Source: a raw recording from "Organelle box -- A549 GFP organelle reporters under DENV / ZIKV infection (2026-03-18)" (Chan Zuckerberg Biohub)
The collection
Live A549 human lung adenocarcinoma cells, each well carrying one GFP-tagged organelle marker, were imaged every 6 h in two uninfected wells, one dengue-virus well and one Zika-virus well, so that organelles and cell shape can be compared with and without infection.

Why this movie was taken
It is one of 16 uninfected control fields for this marker (wells A5 and B5), alongside 9 dengue and 8 Zika fields. It was not chosen for what it shows and may be uneventful. Left: GFP-tagged ATP1B3, a plasma membrane marker, as a maximum projection that may not span the whole cell depth; gamma 0.7, brightest parts can saturate. Right: label-free phase, one plane, reconstructed from brightfield. There is no nuclear or infection channel. Four frames, at 0, 6, 12 and 18 h after the first frame; no virus was added to this well. 0.353 µm per pixel. Cells can move, divide or detach unseen between frames. Display contrast is fixed; bleaching, drift and focus are not corrected. Fields of one well may overlap and are not independent replicates.

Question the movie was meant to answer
Without virus, do the ATP1B3 signal and the number, shape and arrangement of the cells change over 18 h, and if so, how?

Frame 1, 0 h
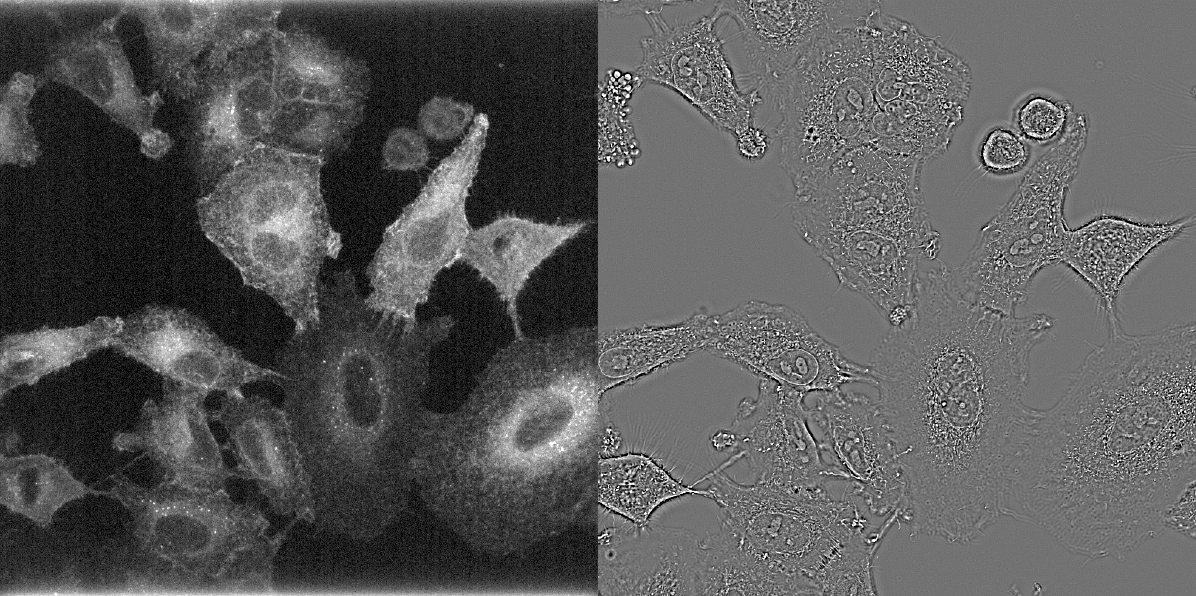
These A549 lung carcinoma cells keep their sodium and potassium gradients with the Na,K-ATPase, and the tagged protein, ATP1B3, is one of its beta subunits. In other work, beta subunits pair with the catalytic alpha subunit in the ER, and only the assembled pair leaves for the Golgi and the surface (PMC8192048), where the pump exports three sodium ions and imports two potassium ions per ATP. The marker should therefore report both the cell outline and the pump in transit. With no virus added, this field tests how much marker and cell shape drift on their own over 18 h.

The pump is now at the surface and inside the cells: ATP1B3 lines free margins, protrusions and contacts within the upper cluster, while nuclei stay dark beside a bright perinuclear zone with puncta, probably ER, Golgi and endosomes, though greater cell thickness there also adds signal. Cells differ in level, and a broad, thinly spread cell is much dimmer than its neighbours.

The culture covers about 70% of the field and is dividing. In an angular cell at the lower left margin, ATP1B3 drops to background in a straight bar about 11 by 5 µm and phase shows no nuclear outline, as expected when chromosomes lined up at metaphase exclude a membrane protein. Two touching round cells, each about 16 µm across, are probably fresh daughters, though they could be poorly attached. A heavily blebbed cell at the left margin may be dying, but blebbing alone does not show this: in another uninfected well, a blebbed pair had respread 6 h later.

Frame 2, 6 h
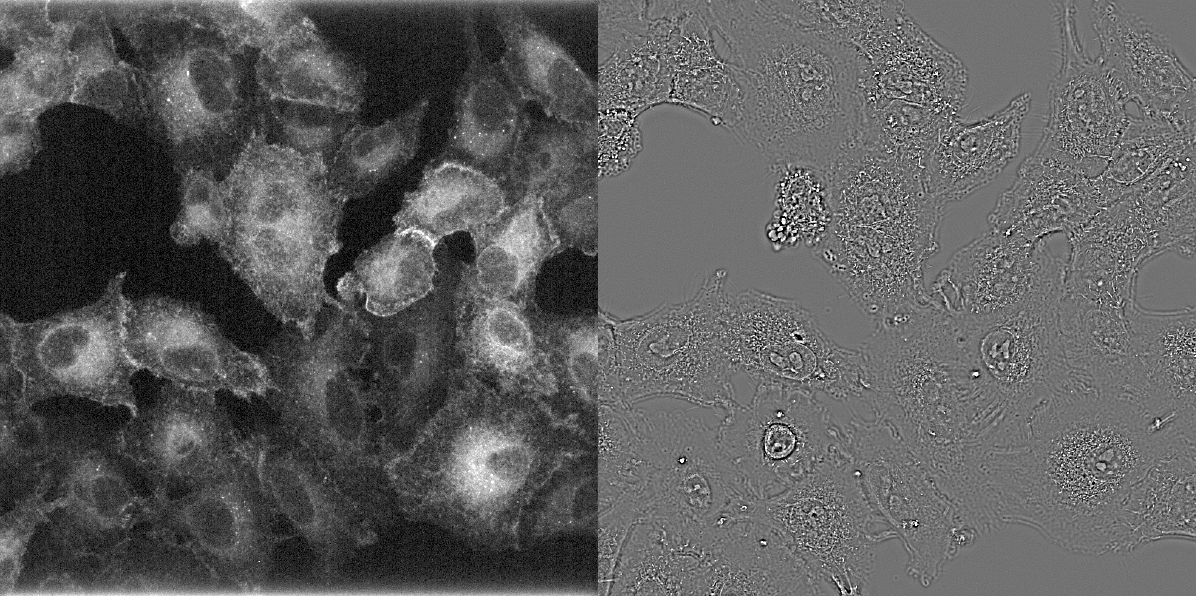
The culture is filling its open space through migration, spreading and probably division, without virus. Cells now cover about 87% of the field, up from 71%, and nuclei counted by eye rise from about 23 to 32. A549 cells elsewhere take about 21 h between divisions (PMC4964947), which would add only about five nuclei in 6 h, and the field has not shifted, so some cells probably walked in from outside. The two round cells are gone, and flat cells near their old position fit respread daughters, though the pair could have detached or moved. Two similarly dim nuclei lie where the broad dim cell had one, suggesting division or a dim neighbour moving in. Near the bright spindle cell and its bright angular neighbour there are now four bright cells, again fitting division.

ATP1B3 still marks surface and perinuclear pools. Two of the bright cells meet at a line about 1.5 to 2 times as bright as their free margins, about what two apposed membranes would give. In what is probably the same large flat cell at lower right, the perinuclear ring has become a one-sided mass, consistent with Golgi and endosomes regrouping. The large central cell holds two nuclei with no ATP1B3 border between them, as it did at 0 h, so it is probably binucleate.

The cell at the left margin is less blebbed and still attached, so it was probably not dying. Beside the central cell, another blebbed cell keeps a nucleus and perinuclear pool, and may be stressed or recently divided. A rounded, refractile body about 13 µm across in the lower-left group could be a rounding cell or a dying one.

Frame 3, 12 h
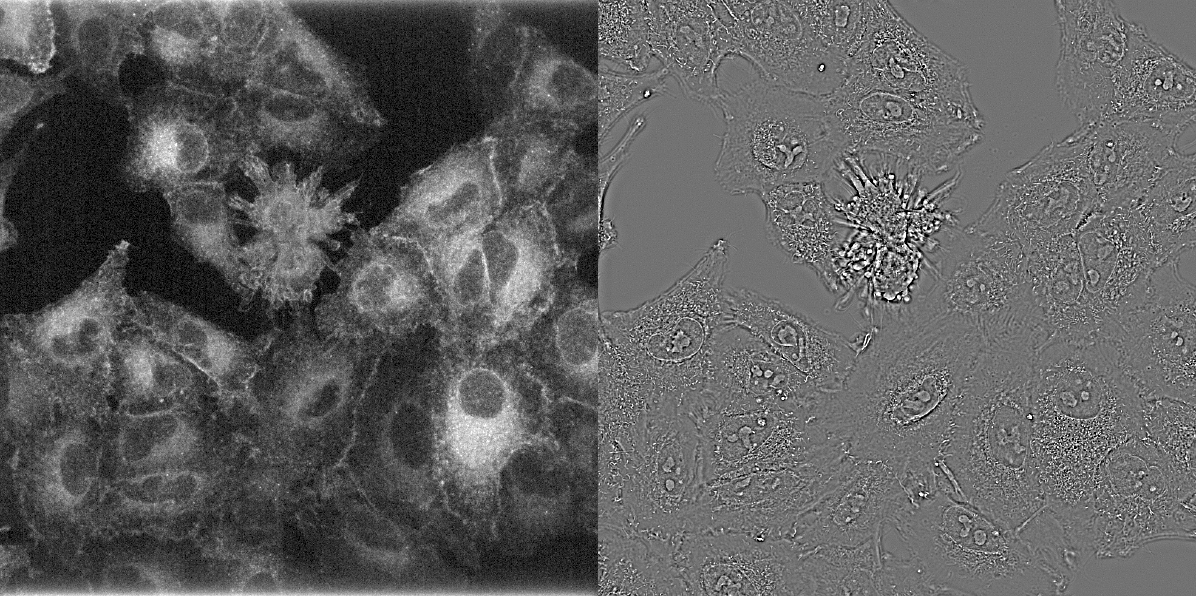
The cells are joining into a more continuous sheet, while the probably binucleate central cell has pulled in its edges, most likely for division. That cell was broad and flat at 6 h; it is now two refractile, blebbed lobes joined at a narrower waist, with radial, finger-like arms. In other cells, mitotic rounding leaves retraction fibres still tethered to the substrate (PMC7614879), and the waist with blebs on both lobes fits mitotic exit. Without a DNA label, a non-mitotic contraction or early death cannot be excluded. ATP1B3 still marks the arms, so membrane covers the retracting cytoplasm. Beside it, a flat cell lies where the blebbed cell was, with its nucleus and bright perinuclear pool in the same order, so that cell probably recovered, though a neighbour could have replaced it.

The gap between the central and right-hand groups persists while lower-left cells pack more closely, consistent with migration and division; cells now cover about 89% of the field, with about 34 nuclei. In the lower-left group, two nuclei lie side by side around the site of the rounded body seen at 6 h, with a line of pump between them, which fits division of that cell. ATP1B3 lines more contacts. The two bright cells that shared the 6 h junction seem to have moved apart and now meet along a dimmer line, but two of their neighbours share a contact about as bright, so a strong contact signal has moved rather than disappeared. Perinuclear pools remain: the one-sided mass in what is probably the same lower-right cell now lies on another side of its nucleus, and an upper-left cell also has a strong one-sided pool.

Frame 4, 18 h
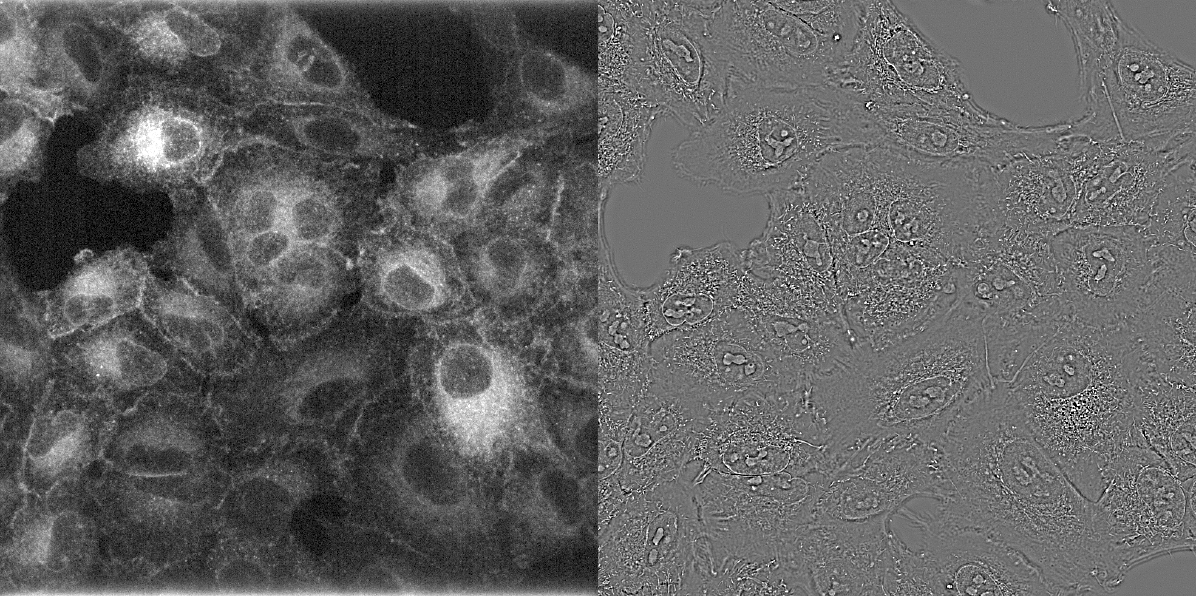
The retracted central cell probably survived and respread, which makes death unlikely and mitosis more likely. Its radial arms are gone, and a broad, flat area with about four nuclei sits where it held two at 6 h. Three of these nuclei surround a shared perinuclear pool with no ATP1B3 border between them. The fourth lies beside its own pool, and a line of pump curves over it and runs on to the edge of the area, so a membrane may separate it at least in part. The doubling fits a binucleate cell that replicated and segregated its chromosomes but cleaved incompletely or unevenly; cytokinesis failure after binucleate mitosis has been filmed in other human cells (PMC5355243). Overlapping daughters or a joined neighbour could look the same.

Neighbours have advanced into the left-hand gap and joined the central and right-hand groups, so cells now cover about 93% of the field, with about 38 nuclei. The pointed lower-left cell has pulled in its protrusion and has ATP1B3-lined contacts with its neighbours, though one side still faces the gap. The two side-by-side nuclei in the lower-left group remain, now with a straight line of pump about 20 µm long between them, probably a contact between sister cells.

The one-sided mass of an upper-left cell is about 1.4 times as bright as at 12 h, and its nuclear rim stands out, perhaps from more pump in the ER and Golgi or from greater thickness. The average over all cell area hardly changes, so this is one cell's change. Without virus, then, cells reshape and pack together over 18 h, while ATP1B3 keeps its surface and perinuclear pools at levels that vary between cells.

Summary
A549 cells send the Na,K-ATPase, with its beta subunit ATP1B3, from the ER and Golgi to the surface, where other work shows it maintains sodium and potassium gradients. The marker shows both the surface and perinuclear pools in every frame. At 0 h the culture was sparse but dividing: one cell was probably in metaphase, and a round pair was probably fresh daughters. By 6 h cells had occupied much of the open right side, and the round pair was gone, fitting respread daughters or lost cells. By 12 h the cells packed closer, and a broad central cell with two nuclei had pulled in to two blebbed lobes with radial arms, most likely in mitosis. By 18 h about four nuclei lay in its place in flat cytoplasm, so it probably respread. Blebbed cells seen at 0 and 6 h also seem to have flattened. Neighbours had joined into a nearly continuous sheet with a few gaps. Migration, spreading and division drove this filling, though no division was followed from start to finish.

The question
Yes, in number, shape and arrangement; the ATP1B3 signal changes little overall. By eye, nuclei go from about 23 to 32, 34 and 38, give or take a few, and cell cover from about 71% to 87, 89 and 93%. Over 18 h division alone could supply this, since A549 cells elsewhere divide about every 21 h (PMC4964947). The jump in the first 6 h is larger than that predicts, and the field did not shift then, so immigration probably adds to it. Three other uninfected fields, two of them in the second well, also filled. Spindle-shaped and isolated cells (0 h) give way to polygonal, contacting cells (12 and 18 h). Mean ATP1B3 signal per cell area rises only about 10%, as it does within a few percent in the other uninfected fields, and crowding or focus could explain that. More of the edge signal comes to lie at contacts, and individual cells brighten or dim. Retraction, blebbing and multinucleation therefore cannot be taken as viral effects by themselves. Four frames and no nuclear marker leave most divisions, deaths and true pump abundance unresolved.

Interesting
First, the central cell probably became more multinucleated. Two nuclei lie there without a border at 0 and 6 h, it forms two lobes at 12 h, and at 18 h about four nuclei lie there, three around one pool and a fourth partly marked off by a line of pump. A binucleate cell may have entered mitosis and cleaved incompletely. Confidence is moderate for mitosis and low for failed cytokinesis, since fusion or overlap also fit. Imaging every 5 to 10 min with DNA and membrane labels would test this.

Second, the large lower-right cell probably changes its perinuclear ring (0 h) into a one-sided mass that moves to another side of the nucleus by 12 h and lasts to 18 h, overlapping granules in phase. Golgi and endosomes may be polarising, or pump may be accumulating in lysosomes. I am fairly sure of the asymmetry, unsure of the organelle; Golgi, LAMP1 and centrosome labels would tell.

Third, the bright 6 h contact is about 1.5 to 2 times as bright as the same cells' free margins, and a contact between neighbouring cells is equally bright at 12 h. Two stacked membranes would give about this much, so no clustering of pump is needed. Beta1 and beta2 subunits bind their own kind across contacts in other work (PMC9322774); whether beta3 does is not shown here. 3D imaging with an inert membrane dye would separate stacking from enrichment.

